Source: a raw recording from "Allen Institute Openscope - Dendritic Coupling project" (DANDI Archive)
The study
The authors image layer 2/3 or layer 5 pyramidal neurons in visual cortex of awake, head-fixed mice free to run on a wheel. A dual-beam two-photon mesoscope records two depths at once. Mice were habituated to Gabor-patch sequences and natural movies, whose patterns were violated in later sessions. The project asks whether coupling between apical dendrites and cell bodies depends on how well visual input matches predictions.

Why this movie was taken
It is one excerpt of many recordings, not chosen for what it shows. Female mouse 655580 (Rbp4-Cre;Camk2a-tTA;Ai93, 114 days old), posteromedial visual area, GCaMP6f in layer 5 pyramidal neurons (brighter when calcium rises with activity). Left: nominal depth 9 µm, aimed at apical dendrites. Right: 347 µm, aimed at cell bodies. Bright cells can ghost at the same spot in the other panel. Gabor sequences run throughout (four 0.3 s images, then 0.3 s blank, every 1.5 s), with pattern-violating sequences at 7.9-10.6 s and 34.9-39.1 s. Recorded running speed is 0 throughout. The clip lasts 50.12 s (160 frames, about 0.31 s each, three raw frames averaged, so single images are barely resolved). Motion-corrected and denoised by the authors; fixed contrast set separately per panel. Scale not recorded.

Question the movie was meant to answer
Does activity in either plane change over time, or differ between regular and pattern-violating sequences, and do the two planes vary together?

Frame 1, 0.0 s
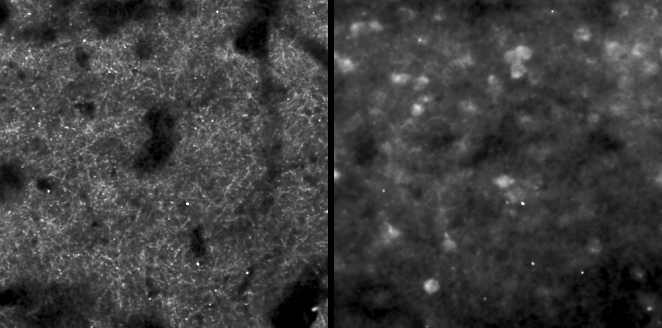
Layer 5 pyramidal neurons carry two partly separate input zones: a soma with basal dendrites deep in cortex, and an apical tuft just under the pia. In other work, the tuft is a main target of feedback from higher areas, while the basal dendrites and soma integrate more local and feedforward drive. Back-propagating spikes carry somatic output up the trunk, and dendritic calcium spikes can carry tuft input down, so the two zones can be tightly coupled or act apart. The experiment asks whether violating a learned image sequence shifts that balance in a higher visual area.

At the start, in a stationary mouse, the superficial plane is a dense felt of fine labelled processes, probably mostly tuft branches from many neurons, interrupted by blood vessels that exclude the indicator. The deeper plane holds scattered somata, some clustered, over a haze of out-of-focus neuropil. A few cell bodies stand out, but one frame cannot separate high calcium from strong GCaMP6f expression. The sharpest points there sit at the same spots as bright points in the tuft plane, so they are probably crosstalk rather than somatic structures. No tuft branch can be traced to its soma, so coupling can be judged only between populations.

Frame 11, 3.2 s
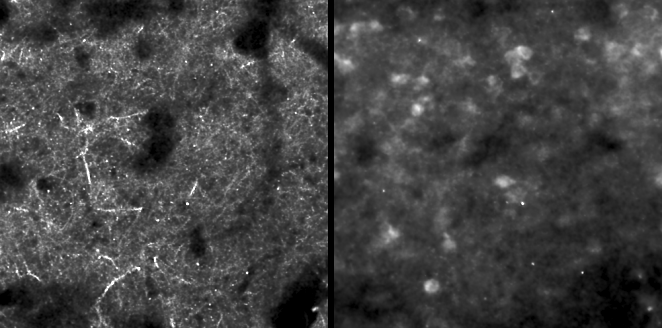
Individual layer 5 tufts are firing brief, branch-wide calcium events against a steady background. Around 0.6-0.9 s a long straight dendrite and at least one separate branch rise together, then fade almost completely by 1.6 s. By 3.2 s a larger event has lit many segments, mostly in one half of the tuft plane, several of them around an apparent branch point. Such extended co-activation suggests one or a few neurons with much of their tuft engaged, by a dendritic calcium spike or back-propagating burst, rather than input to isolated spines.

In the deeper plane one soma rises faintly near 0.9 s. At 1.9 s at least three well-separated somata flare in the same frame while the tufts are quiet, so cells can be recruited together without visible tuft activity. In V1, about 40% of somatic events fade before reaching the distal tuft (PMC6974354), which would fit. Another soma flares strongly at 2.5-2.8 s and has lost only about half its rise by 3.2 s. None peaks with the large tuft event, although the neuropil haze of both planes crests together then. That does not demonstrate uncoupling, since the parent soma may lie outside this plane. Regular sequences are playing, so these tuft events need no pattern violation.

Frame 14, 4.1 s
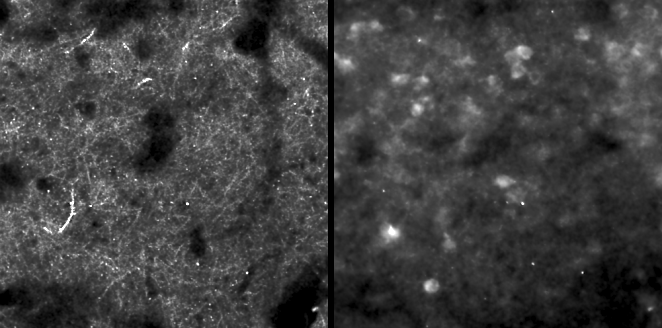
The large tuft event ends and a different set of dendrites takes over, so activity is passing between neurons rather than spreading along one arbor. The segments around the branch point stay bright to 3.5 s and drop together by 3.8 s, as expected if they share one electrical event. Some branches farther away have already dimmed by 3.5 s, and others join near the edge, so more than one neuron probably took part. Deep cells join just then: a diffuse soma at one edge and a cropped soma at the opposite edge both peak at 3.5 s, one frame after the tufts first lit, which fits input shared by several neurons.

By 3.8 s a curved dendrite lights along its length, with several short segments elsewhere. It strengthens by 4.1 s, when a short neighbouring piece, possibly from the same arbor, also brightens.

The triangular soma that flared at 2.5 s fades to 3.8 s, then flares again at 4.1 s almost directly below the curved dendrite's end. The pair could share a neuron, with the tuft rising first, but one co-occurrence at this sampling cannot establish direction, and its 2.5 s flare lacked the dendrite. The soma does not copy the dendrite's shape, so crosstalk alone is unlikely, though it may contribute. Sequences are still regular.

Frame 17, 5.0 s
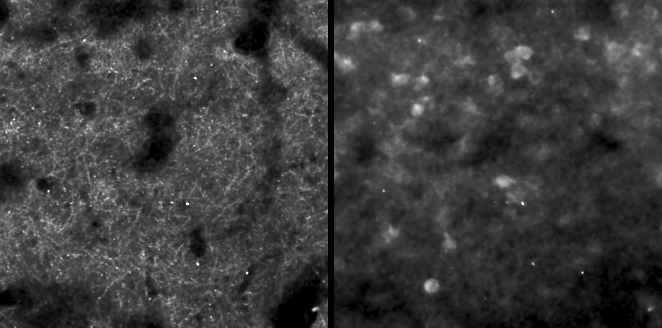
The tuft activity shuts off across the field and the layer 5 population returns to a quiet baseline. The curved dendrite and the other bright segments collapse together between 4.1 and 4.4 s, leaving faint traces, and by 5.0 s no branch stands out. Their shared drop fits brief events ending, with calcium pumped out and buffered and GCaMP6f releasing it.

The soma beneath the curved dendrite outlasts it: still bright at 4.4 s, it falls sharply by 4.7 s and is near its resting level by 5.0 s. That mismatch makes crosstalk a poor explanation for the somatic flare. If the two belong to one neuron, the lag probably reflects faster calcium clearance in a thin branch, with its high surface-to-volume ratio, or a little extra somatic spiking; separate neurons would also fit.

The other prominent somata hold nearly constant, so their brightness probably reflects expression or resting calcium rather than transients. This quieting occurs during regular sequences, before any violation.

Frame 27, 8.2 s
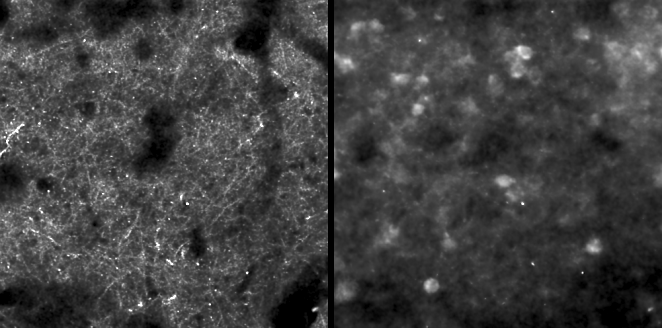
One layer 5 neuron fires a strong burst while most of the tuft plane stays quiet, then many tufts become active together. At 6.0 s, a soma in the clustered group rises abruptly, saturates, and keeps a saturated core to about 7.6 s; by 8.2 s it is still slightly raised. GCaMP6f usually falls faster after a few spikes, so prolonged or repeated firing is likely. Its neighbours barely change, so the drive is cell-specific. Its resting glow did not mean it was silent. A few dendrites brighten briefly at 6.0 s, possibly including its tuft, but are mostly gone by 6.6 s.

At 6.9 s a long dendrite and a second branch flash on as a diffuse soma peaks; as they fade at 7.2 s, two other somata flare. By 8.2 s, scattered tuft segments light up across the field, with a different soma rising below. Such dispersed segments suggest several neurons sharing input. These segments are already rising in the frame where the violating block begins, at 7.9 s. In a related Allen dataset only the fourth image of a violating sequence differs (PMC10192216); if the design is the same here, nothing unexpected appears until about 8.8 s. This event is therefore unlikely to be a violation response, and a similar one at 3.2 s occurred during regular sequences.

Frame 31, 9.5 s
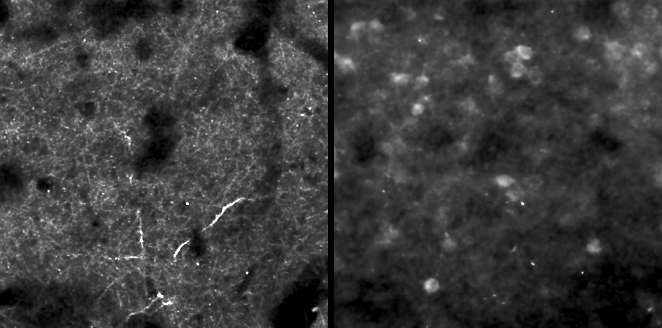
Soma and tuft activity now occur at different times: one deep neuron bursts while the tufts are quiet, then a new group of dendrites fires as that soma recovers. The scattered tuft segments have mostly faded by 8.5 s, when the soma already rising at 8.2 s peaks. It stays bright at 8.8 s and falls below its 8.2 s level by 9.5 s, with no comparable lasting tuft signal.

Between 8.8 and 9.1 s, long dendrites switch on together, including two aligned pieces flanking a vessel, probably one branch partly hidden by it, and a branching segment nearby. They persist at 9.5 s, when another dendrite joins. Branch-wide onset within one frame fits regenerative dendritic spikes or back-propagating bursts, in one or several neurons. No soma brightens with them; the small deep streak beneath one dendrite is probably crosstalk. Their parent somata may be out of plane, so decoupling is unproven.

This onset falls about 0.3 s after the first changed image would appear, near 8.8 s, if only the fourth image differs as in a related dataset (PMC10192216). It is therefore a possible violation response, but a single one, and it resembles earlier events during regular sequences.

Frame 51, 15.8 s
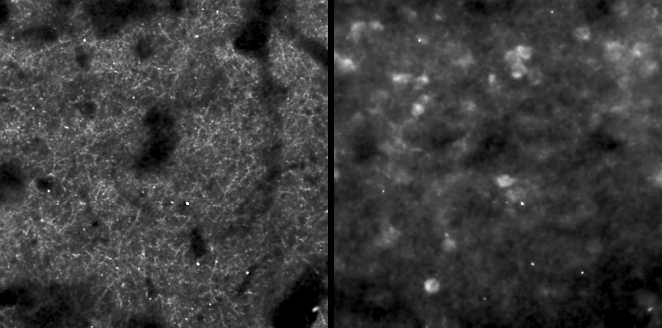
One tuft event ends and a second, previously seen arbor fires, before the layer 5 population shifts to smaller, scattered activity. The dendrites beside the vessel and the branching segment have dropped to faint outlines by 10.4 s. Those outlines persist, so calcium fell rather than the branches leaving focus.

At 10.7-11.0 s a long dendrite, a curved branch and segments between them light together, in the same places as part of the 3.2 s event, and are dark by 11.3 s. Reuse of the same branches points to one neuron, or a fixed few, with much of the tuft engaged. No soma peaks with them, so the parent cell probably lies outside the imaged volume. The onset follows the last probable changed image, near 10.3 s, but the same arbor fired at 3.2 s during regular sequences.

The triangular soma then flares at 11.7 s, dims by 12.6 s and flares strongly at 13.2 s; another deep cell, raised since its 8.5 s burst, peaks at 12.9 s. A third brightens modestly at 13.6 s. Short tuft segments light at 12.6 s, others at 13.6 s and still others at 14.8-15.1 s, with no clear somatic partner. The 12.6 s pieces had joined the arbor at 11.0 s, yet now fire without it, so they may belong to another neuron. By 15.8 s both populations are quiet.

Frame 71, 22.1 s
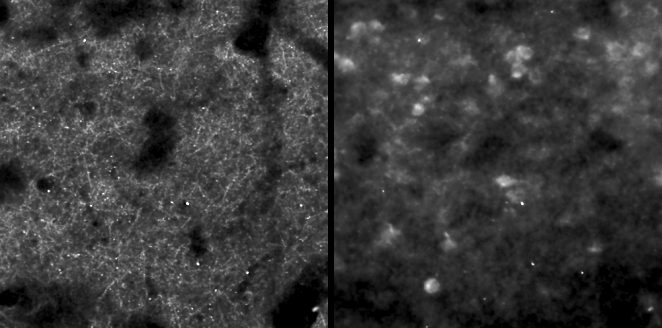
The layer 5 population stays mostly quiet, then many tufts and the triangular soma become strongly active together, tufts slightly first. The soma flares modestly near 18.0 s, when a short dendrite segment also lights near the tuft plane's far edge. It rises again at 19.2 s, peaks at 19.9 s and is nearly at rest by 21.1 s, consistent with a few spikes followed by a stronger burst.

Dendrites beside the large vessel begin to show at 19.2 s, peak with well-separated segments elsewhere at 19.5 s, and are gone by 20.2 s. They are so dispersed that several neurons probably took part, perhaps through shared input. At least two other somata brighten with them, and diffuse deep cells follow at 20.2 s, making this one of the clearer coincidences between planes, although most active tufts lie far from the bright soma and shared arbors remain unproven. Sequences are regular, so a broad tuft event needs no violation.

At 21.4-21.7 s the arbor seen at 3.2 and 10.7 s fires again: its long dendrite and curved branch light together while no soma joins. The neighbouring short segments that accompanied it at 10.7 s stay dark, supporting two separately driven neurons. By 22.1 s the tufts are quiet, while another soma glows weakly.

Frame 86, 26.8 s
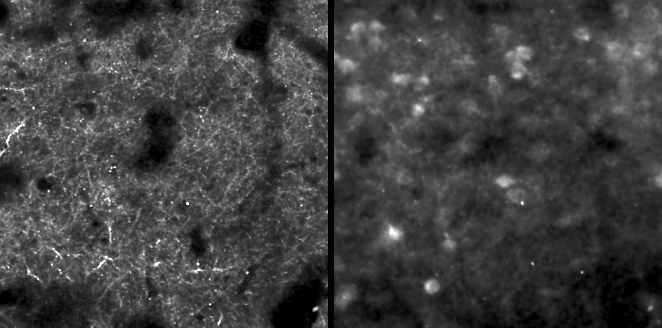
The triangular soma bursts twice more, first while the tuft plane is quiet and later amid widespread dendritic activity. It flares at 22.7-23.0 s, including the stub of a process, and is nearly back to rest by 23.6 s, with no tuft branch rising. Both planes then stay mostly quiet until 25.2 s, when a short dendrite lights.

At 25.8 s the recurring arbor, last active at 21.4 s, fires for a fourth time, with its neighbouring short segments leading: those peak at 25.8 s and have dimmed by 26.2 s, when the long dendrite and curved branch peak. No soma joins. The offset again suggests two neurons often recruited close together rather than one.

At 26.8 s a largely different set of dendrites is bright, including a strong branch at the field's edge that also lit at 8.2 s, and the triangular soma flares again. This second flare is rounder, so an overlapping neighbour cannot be excluded. Several other somata also glow, so shared input probably reached several neurons.

The match between planes therefore varies from event to event even during regular sequences. A tuft outside the imaged plane could explain the unmatched first burst, as could somatic spikes fading before the tuft.

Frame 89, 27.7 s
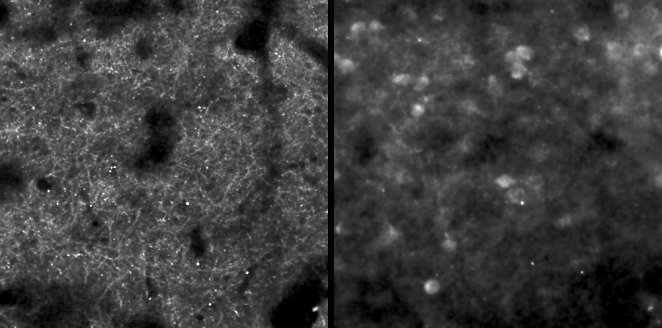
The shared burst ends in both planes, most of the tufts losing calcium faster than the deep neuron. By 27.1 s the scattered dendrites have fallen to about a third of their peak, while the triangular soma keeps about half; both are near rest by 27.7 s. The strong branch at the field's edge is an exception: it still holds about 60% at 27.1 s and then falls in step with the soma. The lag seen at 4.1-5.0 s is therefore repeated only in part. Slower calcium clearance in a large cell body probably contributes, but branches differ too, perhaps because some kept firing or are thicker. As it dims, the soma keeps a pointed outline and process stub, making the overlapping neighbour suggested earlier less likely.

The other somata that glowed at 26.8 s also fade, consistent with one brief, shared episode. Activity then passes to other neurons: two cropped somata at opposite edges both rise after 27.1 s, one modestly with a peak at 27.4 s, the other intense through 27.4-27.7 s. The tufts stay quiet, although the new cells' tufts may lie outside the field.

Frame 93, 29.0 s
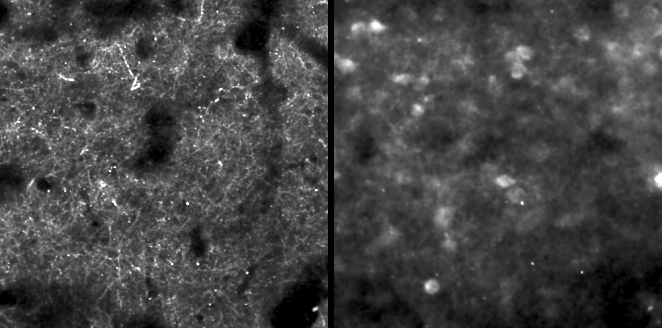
The layer 5 population goes from near silence to one of its broader shared episodes, with different dendrites recruited in quick succession. The partly cropped soma that was intense at 27.7 s has lost more than half its rise by 28.1 s, and apart from a short dendrite at 28.1 s the tufts stay quiet through 28.4 s. At 28.7 s several segments fire around the large vessel and toward the nearby edge. By 29.0 s most have faded, while a long branching dendrite and many short segments light across the opposite half. No arbor visibly links the two sets, so they probably belong to different neurons activated in turn.

Deep cells join mainly in the second wave. An edge soma makes about a third of its rise at 28.7 s and saturates at 29.0 s, while two somata at the opposite side, a diffuse cell body and the surrounding neuropil also brighten. The haze of the deeper plane reaches its highest level so far. Near-simultaneous recruitment of scattered cells favours shared input over a single neuron's burst. The first tufts lead most somata, but this sampling cannot show that they drove them. Sequences are still regular.

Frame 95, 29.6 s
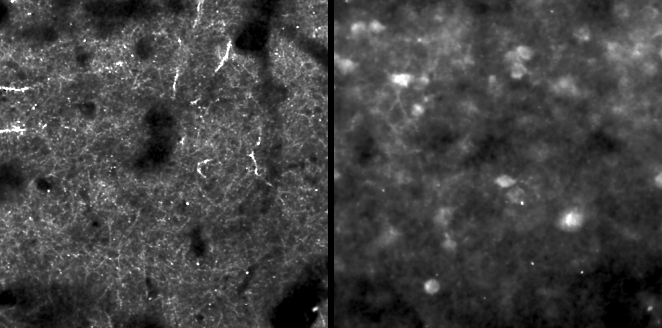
The shared episode continues as a relay: the neurons active at 29.0 s fall silent while a third set takes over. The branching dendrite is still lit at 29.3 s but gone by 29.6 s. Meanwhile, branches near the large vessel begin to show at 29.3 s, and by 29.6 s several are intense, along with a curved central segment and two parallel dendrites at the opposite edge. Their spacing suggests several neurons, each probably with a branch-wide calcium event, rather than a signal travelling along one arbor.

The deep cells turn over too. The saturated edge soma decays steadily, and a diffuse soma peaks at 29.3 s. By 29.6 s two other, well-separated somata burst, one with thin processes beneath it that are probably its basal dendrites. Neither soma has a matching bright shape above, arguing against crosstalk. Both planes thus recruit new cells within the same 0.3 s, consistent with shared input, but parentage remains unknown. Sequences are still regular.

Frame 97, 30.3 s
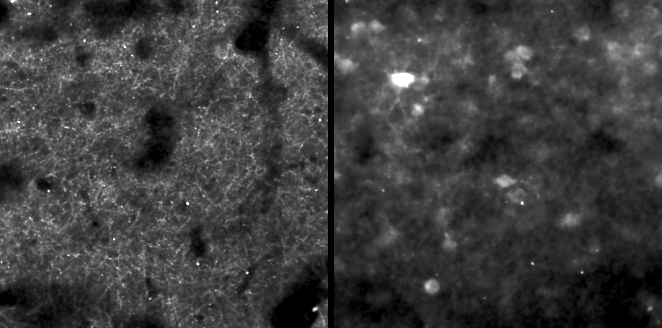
The shared episode ends in the tufts, but one deep neuron keeps firing or holding high calcium. All of the dendrites lit at 29.6 s dim together by 29.9 s and are essentially gone by 30.3 s, so the relay recruits no fourth set of branches.

Below, the two bursting somata part ways. One declines modestly at first, then falls to roughly a third of its rise by 30.3 s. The other brightens to saturation at 29.9 s and stays there, so its true peak is hidden. Its thin processes brighten with it at 29.9 s, supporting their identity as basal dendrites, and have lost about half that rise by 30.3 s while the soma remains saturated. This probably reflects faster calcium clearance in thin branches, although saturation could hide some somatic decline.

The somatic rise as the visible tufts fall suggests continued spiking without matching tuft activity in this field, but its own tuft may lie elsewhere. The surrounding neuropil also dims, consistent with waning population activity. Sequences remain regular.

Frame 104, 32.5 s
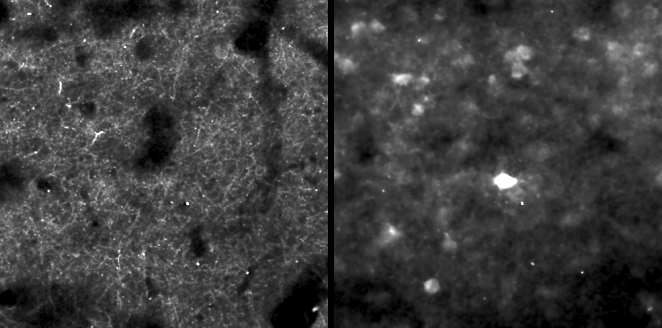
One soma and one set of tuft branches now fire together twice, giving the movie's best candidate so far for a neuron seen in both planes. At 30.9 s a branching dendrite and two short pieces near it light up just as a central soma saturates. By 31.5 s the branches are dark while the soma declines, dimming further at 31.8 s. Both rise again at 32.2 s and peak at 32.5 s, the branches in nearly the same pattern. They lie at different positions, so crosstalk is unlikely. Back-propagating bursts or dendritic spikes in one neuron would fit, but so would separate cells sharing input. The roughly 1.6 s interval is close to the 1.5 s sequence period, hinting at stimulus locking, though two events cannot establish it.

Other cells do not follow this pairing. A cropped edge soma flares at 30.6 s, just before the pair's first event. The long straight dendrite seen at 0.6-0.9 s fires again at 31.8-32.2 s and fades as the soma bursts, so this branch too is reused. The soma saturated earlier decays to near rest by 31.8 s, and the triangular soma joins at 32.5 s. Sequences remain regular.

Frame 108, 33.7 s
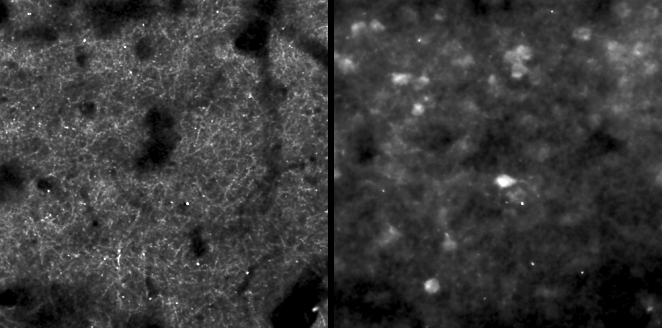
The candidate pair separates again as its shared event ends: the tuft branches lose calcium quickly, while the central soma clears slowly. The branches are only a faint trace by 32.8 s and gone by 33.1 s, whereas the soma shrinks out of saturation gradually and is still clearly raised at 33.7 s. This repeats the order after 30.9 s, so it fits one neuron with faster clearance in thin branches, though a few extra somatic spikes or two separate cells would also fit. A third joint event near 34 s would strengthen the idea of locking to the 1.5 s sequence.

The triangular soma that joined at 32.5 s peaks at 32.8 s and drops sharply by 33.1 s, a much briefer transient that suggests fewer spikes. Around 33.4-33.7 s the long straight dendrite that fired at 31.8-32.2 s brightens again, at less than half its earlier strength, while the central soma is still falling; it is therefore not a reliable partner of that soma. Small scattered puncta join by 33.7 s, with no soma rising below. Other somata hold steady, and sequences remain regular.

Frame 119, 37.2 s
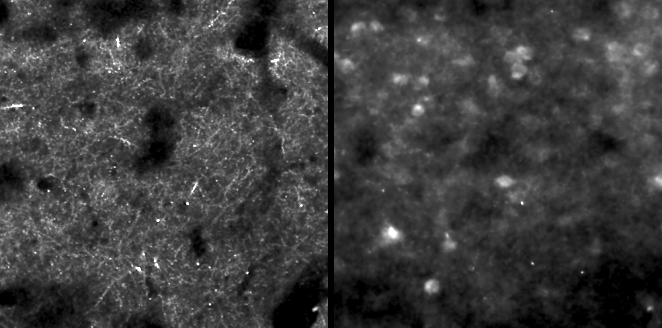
The expected third joint event of the candidate pair does not appear: the central soma keeps dimming through 34.4 s with no tuft branches lit, and drifts down to a faint glow by 37.2 s. This weakens locking to every 1.5 s sequence, though not the idea that soma and branches share a neuron.

Other layer 5 neurons then take over. A soma near the deeper plane's edge is intense at 35.0 s as a few short tuft segments appear. These are the segments that lit at 3.8-4.1 s. They strengthen at 35.3 s while the soma dims, and remain bright at 35.6 s, when the triangular soma flares, as it also did at 4.1 s; all the segments are nearly dark by 35.9 s. The repeat suggests a shared input to these segments and that soma, although the soma has fired many times without them. This begins within about 0.1 s of the 34.9 s block onset, probably too early for a violation response.

The triangular soma recovers by 36.6 s and flares again at 37.2 s with widely scattered dendrites and another edge soma. That wider episode, probably shared input to several neurons, falls within the violating block, but it begins at 36.9 s, between the times when changed images are likely, and resembles episodes during regular sequences.

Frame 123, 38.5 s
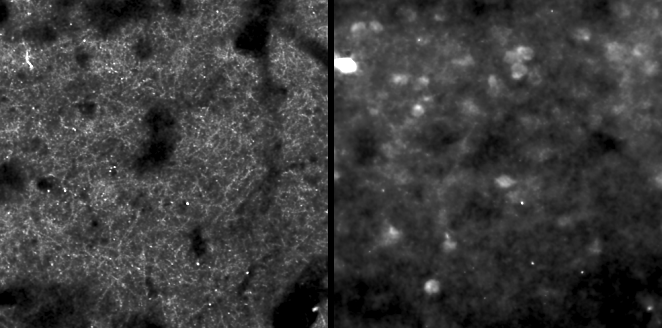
The shared episode ends and a single deep neuron then bursts, with one tuft branch active almost directly above it. The scattered dendrites have largely dimmed by 37.5 s and are back to background by 37.8 s, while the soma that flared twice settles a little more slowly and the other edge soma also fades.

At 38.1 s a different soma, at the opposite edge, jumps from a faint glow to saturation within one frame, and a short forked dendrite lights up in that same frame. Both are still bright at 38.5 s. They are slightly offset and differ in shape, so crosstalk is unlikely. Because layer 5 apical trunks generally climb toward the pia, this is a plausible second soma–tuft pair, though no trunk is visible. Thin branches have usually dimmed quickly here, so the sustained dendritic signal probably reflects repeated spiking or a prolonged dendritic event. The violating block is still running, but recruitment of one cell with quiet neighbours is not a population-wide violation response.

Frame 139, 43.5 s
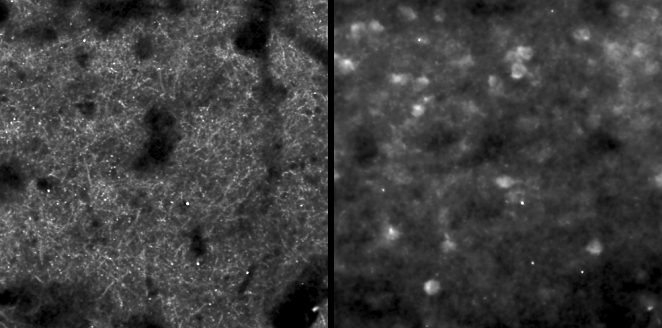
The second candidate pair separates as its burst ends, with the tuft branch again losing calcium before the soma. The forked dendrite has halved by 38.8 s and faded by 39.4 s, while the soma is still intense; by 40.0 s the soma keeps about a third of its rise and it is near rest by 40.7 s. One neuron with faster clearance in thin branches still fits.

Tuft activity then moves to other neurons. Many scattered segments are active at 40.0 s, and a largely different set, including a long diagonal dendrite, at 41.0 s, with no strong somatic partner in either frame. This broad episode follows the violating block's end at 39.1 s, so regular sequences again suffice, although an after-effect of the block cannot be excluded.

By 41.9 s the relation reverses: one deep soma flares while the tufts are quiet, then dims by 42.6 s as several long dendrites light up. These are the recurring arbor of 3.2, 10.7, 21.4 and 25.8 s, firing for a fifth time without a somatic partner, so its cell body almost certainly lies outside the imaged plane or field. At 43.2 s a soma near the deeper plane's edge brightens alone. At 43.5 s the tufts are quiet again, the soma of 41.9 s is modestly raised and the triangular soma brightens.

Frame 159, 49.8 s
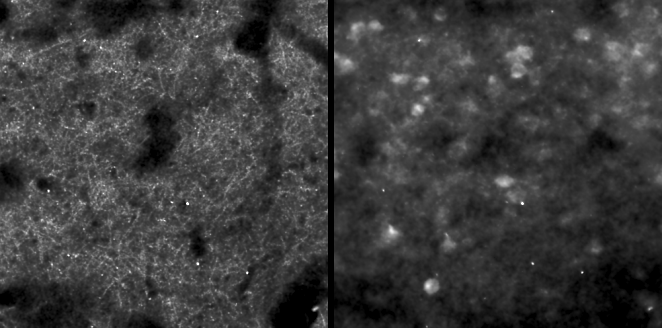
Layer 5 somata fire in one more shared episode before the clip ends in sparse activity. At 43.8 s a clustered soma saturates, an edge soma becomes intense and several others rise, while short tuft segments light; these include segments that fired at 11.0, 12.6 and 25.8 s without the neighbouring arbor. The neuropil haze of both planes crests in the same frame, favouring shared input to many cells during regular sequences. A diffuse, probably out-of-focus soma peaks just afterwards, at 44.4 s.

The soma that flared at 41.9 s bursts strongly at 44.8-45.1 s. At 45.7 s one long dendrite and a small piece beyond it light up as a cropped soma at the same edge brightens. The dendrite is dark by 46.3 s, while the soma still keeps about a quarter of its rise at 46.6 s. They are offset, so this could be one neuron or two cells sharing input.

A short dendrite at 47.3-47.6 s, then a branching group and a separate edge dendrite at 48.2 s, have no strong somatic partner. At 48.9 s the diffuse soma and the 45.1 s cell flare together with the tufts quiet. Both have largely recovered by 49.8 s, when the triangular soma flares. Across the clip single-cell matches between planes are inconsistent, and activity shows no clear dependence on violations.

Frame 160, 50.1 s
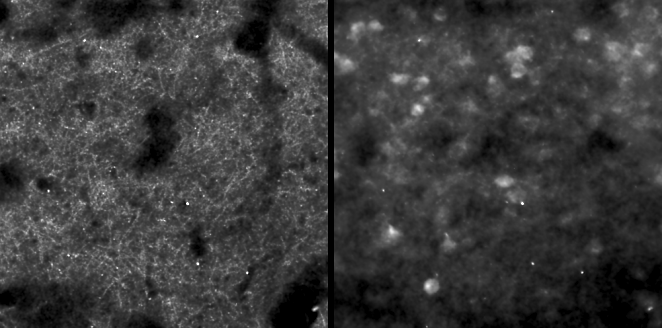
The layer 5 population ends the clip quiet apart from one cell: the triangular soma with its process stub, which flared at 49.8 s, is just as bright in this last frame. It was close to rest at 49.5 s, so its brightness is a new calcium transient rather than strong expression, and its decay lies beyond the clip. No tuft branch lights with it, as in several of its earlier flares. Its tuft may lie outside the field, or modest spiking may fade before reaching it.

The round soma low in the deeper plane has stayed nearly constant from start to finish, so its glow probably reflects strong GCaMP6f expression or high resting calcium, not a transient. The pair of central somata and the upper cluster are also steady here, although members of both have fired earlier, and the surrounding neuropil barely changes.

The shared stillness does not demonstrate coupling, because both planes are often near baseline between sparse events. Regular sequences are playing, so quiet intervals, like the broad tuft episodes seen earlier, occur without a violation. Firm evidence on coupling would need many repeats of each sequence and dendrites traced to their own somata.

